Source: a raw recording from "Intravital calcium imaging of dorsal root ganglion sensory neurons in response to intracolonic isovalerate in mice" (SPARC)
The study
The authors image the exposed L6 dorsal root ganglion of live, isoflurane-anaesthetised NaV1.8-GCaMP6s mice, with the spine stabilised, to ask whether isovalerate (200 μM) delivered into the colon through a rectal catheter affects sensory neurons, and whether serotonergic signalling is involved. A separate group receives alosetron, a 5-HT3 receptor antagonist, 10 minutes before isovalerate.

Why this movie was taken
It is one of many recordings from males and females with or without alosetron, collected to compare neuron activity at baseline and after the enema. This mouse is in the alosetron plus isovalerate group and has at least two other files (Image1, Image3). Grey is GCaMP6s in NaV1.8 neurons, brighter when calcium rises. Single-panel confocal view; 433 frames, about 1 per second, 0 to about 439 s; 1.66 µm per pixel (field about 850 µm). Lightly smoothed, gamma 0.7, one contrast throughout; movement is not corrected. The enema time and the protocol step covered are not recorded, so the file may not include a stimulus. Whether frames are single planes or projections is not stated. It was not selected for its content and may be uneventful.

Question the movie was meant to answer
Does the calcium signal of individual L6 neurons change during this recording in an alosetron-group mouse, and if so, when and in which cells?

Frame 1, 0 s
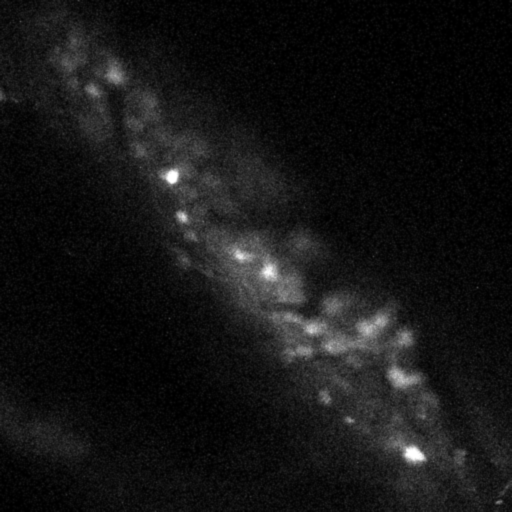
The L6 dorsal root ganglion houses cell bodies of sensory neurons that carry signals from pelvic viscera, including the distal colon, and from somatic tissues to the spinal cord. NaV1.8 neurons, mostly nociceptors, express GCaMP6s here. When spikes reach the soma, voltage-gated calcium channels open and the reporter brightens, then fades over seconds. In other mouse work colorectal neurons make up less than 10% of L6 neurons (PMC6513768), so a purely colonic stimulus should engage few cells.

In other work, isovalerate activates enterochromaffin cells through the receptor Olfr558 (PMC13257258), and the serotonin they release can act on 5-HT3 receptors of nearby afferent endings. Alosetron blocks those receptors, so this mouse helps test whether the neurons' activity depends on that route, although this file may contain no stimulus.

At this moment the labelled neurons form an oblique band of clustered somata through the ganglion. Most are dim, consistent with low resting calcium, while a few compact profiles, roughly 20–30 µm across and so compatible with small-diameter neurons, are much brighter, one in the upper third of the band and one toward its lower end. These could be firing, have high resting calcium from stress or surgical injury, or simply express more sensor or lie in better focus. One frame cannot separate these; a rise and decay in individual cells would indicate activity.

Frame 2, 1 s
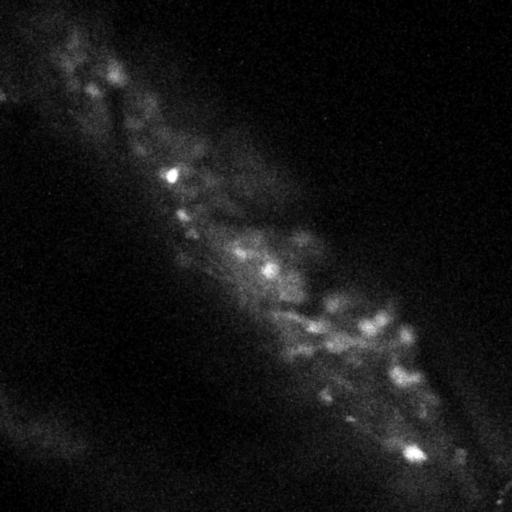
No neuron shows a convincing calcium response over this second. The two brightest cells, one in the upper half of the band and one near its lower end, stay about as bright as before, and the dim majority stays dim. GCaMP6s takes a fraction of a second to rise and seconds to fade, so this constancy over one second cannot tell sustained firing or raised resting calcium from heavy sensor expression.

What did change is the tissue: most of the ganglion shifted together by a few micrometres. Paired somata in the lower half look slightly crisper, while others nearby look softer. Neighbours changing in opposite ways as they move together fits a small change in focal depth, probably from breathing or pulse transmitted through the spine, better than firing. This sets a caution for later frames: a real response should outlast such shifts and stay confined to particular cells.

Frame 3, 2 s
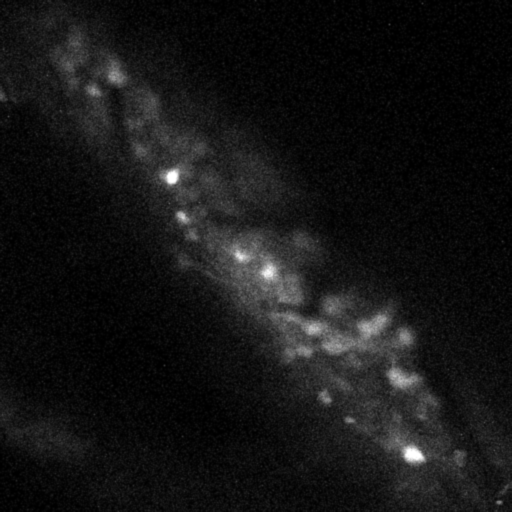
The ganglion's neurons again show no convincing calcium response. The two brightest somata remain bright and the dim majority stays dim, so these cells are either quiet or holding a steady level that two seconds cannot interpret.

The ganglion as a whole moved again by a few micrometres, and the paired somata in its lower half, crisper a second ago, now blur into one softer profile. At the same time, two small neighbours on the opposite edge of the band separate more clearly. A fall in calcium would dim a cell without erasing the boundary between two somata, and GCaMP6s usually needs longer than a second to fade. The reversal therefore strengthens the earlier reading that tissue is moving through the focal plane, probably with breathing, though two intervals cannot establish a rhythm. For this lower cluster, brief brightness changes are poor evidence of firing.

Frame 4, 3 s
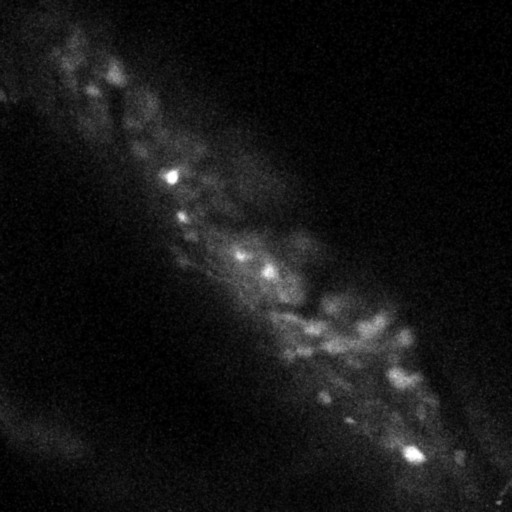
No labelled neuron mounts a recognisable calcium response over this second. The two brightest somata and the two moderately bright ones in the middle of the band hold their level, and no dim cell lights up on its own.

The small changes are again in the lower half, where the paired somata regain a faint notch between them while a small isolated soma nearby loses its sharp outline and looks rounder. The brightest cells above and below barely move, so the ganglion is probably flexing or tilting slightly through the focal plane, rather than sliding as a rigid block.

The two brightest somata also sit close to the top of the display range, so a modest further rise in their calcium could be hidden, and their apparent steadiness is weaker evidence of quiet than it seemed. The dimmer neurons have more room to show a response, but three seconds without one is too short to call them silent.

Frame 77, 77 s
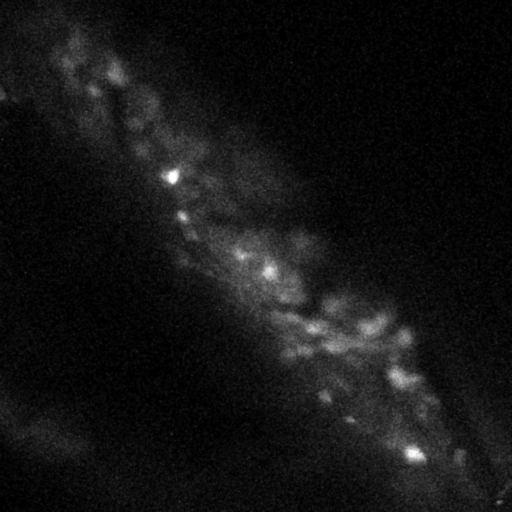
One small soma in the lower cluster fires in short, separate bouts, the first convincing cell-specific activity in this recording. Its calcium signal rises within about a second, brightens it roughly 1.5-fold on the display, and falls back over three or four seconds, at about 20, 33 and 62 s, with a weaker rise near 71 s. Neighbouring somata at the same depth do not brighten with it, so tissue movement cannot account for the rises. The rise and the slower fall fit a brief burst of spikes, calcium entry at the soma and then clearance by pumps and internal stores. By 77 s the cell is back at its resting level.

The two brightest somata show no such rises and remain brightest, which favours heavy sensor expression or sustained raised calcium.

The upper of the two moderately bright somata in mid-band dims, by nearly a fifth on the display and mostly within the first 40 s. Its lower neighbour and the paired somata of the lower half dim more modestly over the same minute, so photobleaching or settling of the tissue explains this better than a fall in one cell's calcium. Nothing reports a stimulus here, so the bursting cell could be discharging spontaneously or answering an unseen input.

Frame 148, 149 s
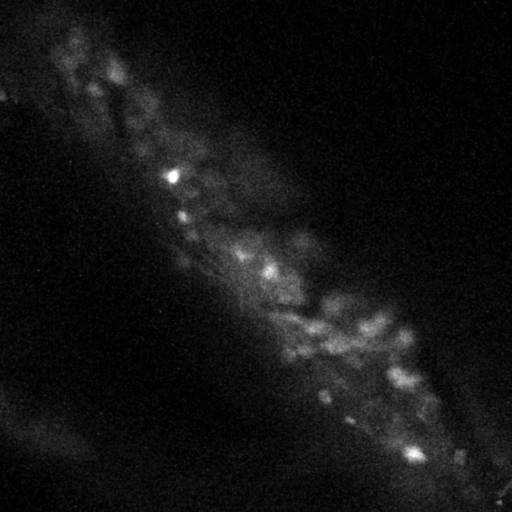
This is the quietest stretch so far: the small lower-cluster soma that had been bursting produces only one modest rise, at about 110–115 s, and no other labelled neuron shows a convincing event over the 72 seconds. At 149 s it is again at rest. A cell that fires several bouts in one minute and almost none in the next is irregular rather than a steady pacemaker, as expected if its drive, or its own excitability, waxes and wanes.

The two brightest somata still stand out without transients. The lower one loses a few per cent gradually, which fits bleaching or slow focal drift more readily than a burst ending, because there is no abrupt step. Strong sensor expression or sustained raised calcium remain possible, and near-maximal brightness may hide small changes in the upper one.

The upper moderately bright soma in mid-band has settled at its lower level and is now almost steady, so its early dimming was not a passing breath. Fine strands along the mid-band edge, probably sensory axons, keep the same contrast apart from breathing-scale flicker, so there is no sign of a large lasting change in depth. Without a known stimulus time, the quiet cannot be credited to alosetron.

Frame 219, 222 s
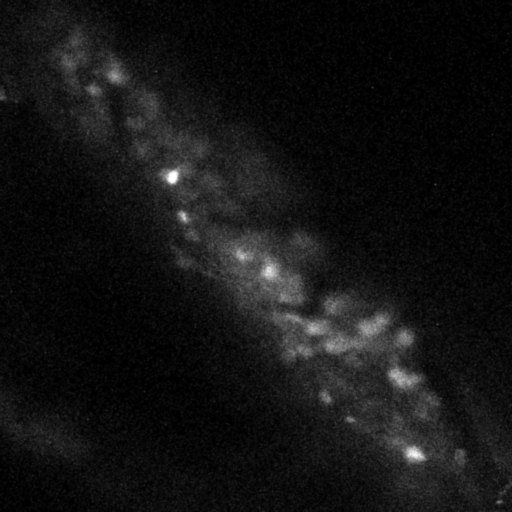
The bursting neuron of the lower cluster enters a much longer high-calcium state, and for part of it other neurons join. After short bouts at about 153 and 164–172 s, its soma brightens again near 177 s, stays near-saturated until about 201 s and settles over the next ten seconds. GCaMP6s would have begun to fade after a single burst, so roughly 24 seconds at this level probably reflects sustained or repeated firing, although saturation hides its internal rhythm.

About eight seconds into this bout a dim neuron at the outer edge of the band, some 235 µm away, rises by about 80% on the display and falls again, at 184–191 s. A soma just below and beside the long-firing cell brightens at 184–188 s and weakly again near 213 s. Its time course differs from that of its bright neighbour, so it is not merely catching that cell's glow. Sequential recruitment like this would fit a growing input that reaches cells of different threshold, such as a hollow organ filling or contracting, but one episode could also be chance overlap.

By 222 s all three are near rest. The two brightest somata took no part, so their light still looks like sensor expression or steady calcium. The activity shows that the ganglion is not silent but carries no mark of isovalerate or of alosetron.

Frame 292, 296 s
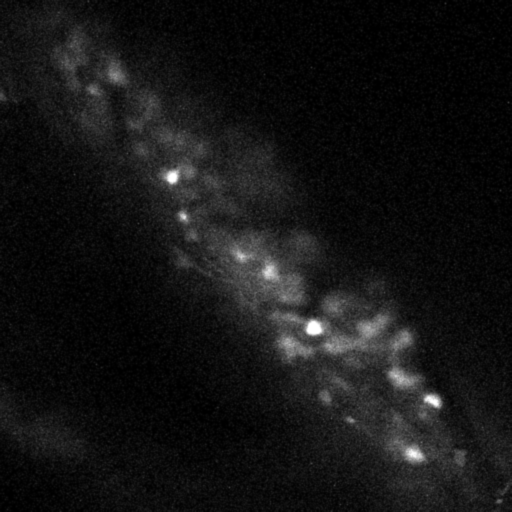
A broad recruitment of L6 neurons is beginning. The lower-cluster neuron led it: after a shorter double bout at about 233–246 s it re-entered a long high-calcium state near 275 s and is still near-saturated. A small soma above the lower bright cell also rose weakly near 234 s. From about 284 s the soma below the bursting cell climbs, and at about 291 s the neuron at the outer edge of the band, about 235 µm from the leader, jumps to near-saturation in about a second. Within two or three seconds others follow, including a soma beside the outer group and one beside the upper persistently bright cell, more than 500 µm from the outer-edge neuron.

These rises are real calcium signals rather than a change of focus: cells switch on at different moments, no measured soma dims in exchange, and the persistently bright somata hold their level. The outer-edge cell stays bright through several seconds of breathing movement, which fits continued firing.

This is the second long bout of the lower-cluster neuron that the outer-edge neuron joins, this time about 15 seconds after onset. A shared and growing input is therefore more attractive, for example pressure rising in the colon or bladder and crossing the thresholds of successive afferents. Body movement, an enema or changing excitability of the ganglion could do the same. Nothing here names the trigger, so it says nothing about whether alosetron worked.

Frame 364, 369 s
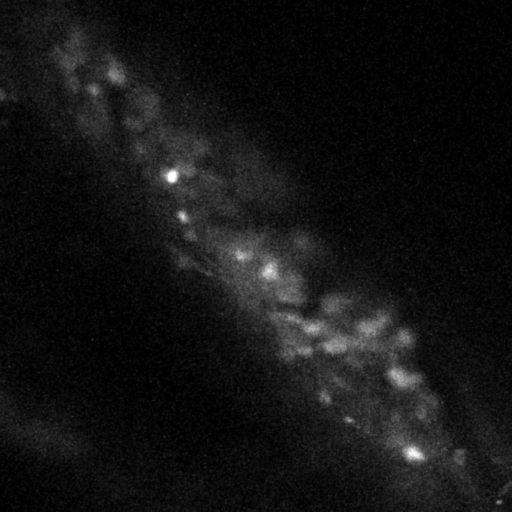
The recruitment sweeps through the ganglion and then subsides. Around 301 s about 18 of some 110 measured somata or soma-like patches are raised together, and about 26 rise at some point between 296 and 321 s, spread along nearly the whole visible band. Most peaks are modest and last 5–10 seconds. The elongated somata of the lower cluster and dim cells near the outer group peak at about 300–304 s, and a cell at the upper end only near 317 s. None dims and the persistently bright somata stay level, so a focal shift does not explain it. The outer-edge neuron falls to half by about 300 s and the lower-cluster neuron is near rest by about 314 s, as expected when firing stops and calcium is pumped out or taken into stores.

So wide a recruitment exceeds what the small colonic share of L6 neurons would suggest if all were colonic. Other pelvic or somatic afferents, a movement, or excitation spreading within the ganglion may contribute. Full recovery argues against injury-driven calcium loading.

Afterwards activity is sparse again. The lower-cluster neuron bursts at about 332–340 and 346–354 s, an elongated soma beside it fires on its own at about 356–368 s, and the soma beside the upper bright cell starts a second rise near 364 s. At 369 s the first is at rest and the last still raised. The cause remains unrecorded, and alosetron's effect untested.

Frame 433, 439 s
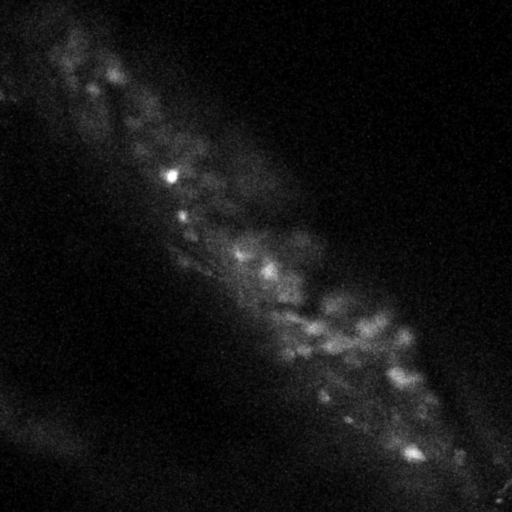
The ganglion has returned to sparse firing, not to silence. The lower-cluster neuron keeps bursting, at about 374–383, 399–404, 414–419 and 424–428 s, each time falling back close to rest, and it happens to be between bouts at 439 s. The soma beside the upper persistently bright cell stays moderately raised into the start of this interval and rises again at about 400–405 s. The outer-edge neuron stays at rest, and no second ganglion-wide recruitment occurs. That the burster continues without its companions shows that its short bouts alone do not recruit them.

The elongated soma beside the burster looks softer than at 369 s mainly because its own calcium was still falling then from a separate event, reaching its earlier level within several seconds.

For the study's question, individual neurons clearly change: one bursts throughout, and a broad group rises together between about 286 and 321 s and recovers. The recovery suggests these cells kept their ability to restore calcium. Spontaneous discharge, distension, movement or isovalerate could each supply the drive. Without an enema time or untreated comparison, neither the group event nor the sparse activity around it can be credited to isovalerate or to alosetron.

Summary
NaV1.8 neurons in the L6 ganglion report firing as GCaMP6s brightening, because spikes that reach the soma let calcium in. Three patterns share this recording. One small lower-cluster neuron bursts from about 20 to 428 s: short bouts of a few seconds to about ten seconds, and two long ones at about 177–201 and 275–309 s. A few neurons, including one at the outer edge about 235 µm away, join those long bouts. During the second, a recruitment spreads along the visible ganglion: 27 of about 110 measured somata or soma-like patches rise between about 286 and 321 s, with some 18 raised together near 301 s, and nearly all recover. The two brightest somata never show a transient, so their light is probably heavy sensor expression or steady calcium. A few cells, chiefly bright ones, lose signal over the first minute, which fits bleaching or settling tissue.

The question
Yes, individual neurons change. The lower-cluster neuron does so repeatedly; the outer-edge neuron twice, at about 184–191 and 290–305 s; an elongated soma beside the burster at about 298–319 and 356–368 s; a soma beside the upper bright cell at about 293–306 s and again after 364 s; and many others once, weakly, at about 291–321 s. No patch falls in exchange, and comparable stretches elsewhere hold none to two such rises besides the burster, so movement or focus does not explain the group event. Some patches may be out-of-focus or overlapping cells, so the count is approximate, and clipping hides the true height of the largest rises. With no enema time, neither a response to isovalerate nor an effect of alosetron can be judged. The same neuron also bursts in another recording of this field from the same mouse, without the wide recruitment. In other work about 10% of neurons in control mice are classed as spontaneously active (PMC11017743), so sparse bursting needs no gut stimulus.

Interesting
1. The burster leads and others follow. The outer-edge neuron joins about 8 s into the first long bout and about 15 s into the second. In a third recording from this mouse, what appear to be the same two cells and the soma beside the burster are active again, the burster first and the others about 15 frames later. I am fairly confident that the burster leads; the cause is a guess. Afferents of rising threshold answering a slow pressure ramp in colon or bladder would do this. Recording both pressures, then emptying the bladder, would test it.

2. The group event is wider than the colonic share of L6 neurons, below 10% in other work (PMC6513768), would predict if colonic afferents alone responded. Mixed pelvic and somatic input, or an unrecorded body movement, is plausible. Muscle recording, and retrograde labelling from colon and bladder, would show which cells took part.

3. Excitation might instead spread within the ganglion through satellite glia or gap junctions. Cells far apart rise within two or three seconds of each other, and dye coupling was absent from neurons of young uninjured mice in other work (PMC9916822), so I favour shared input. Blocking conduction in the spinal nerve should abolish shared input but spare local spread.

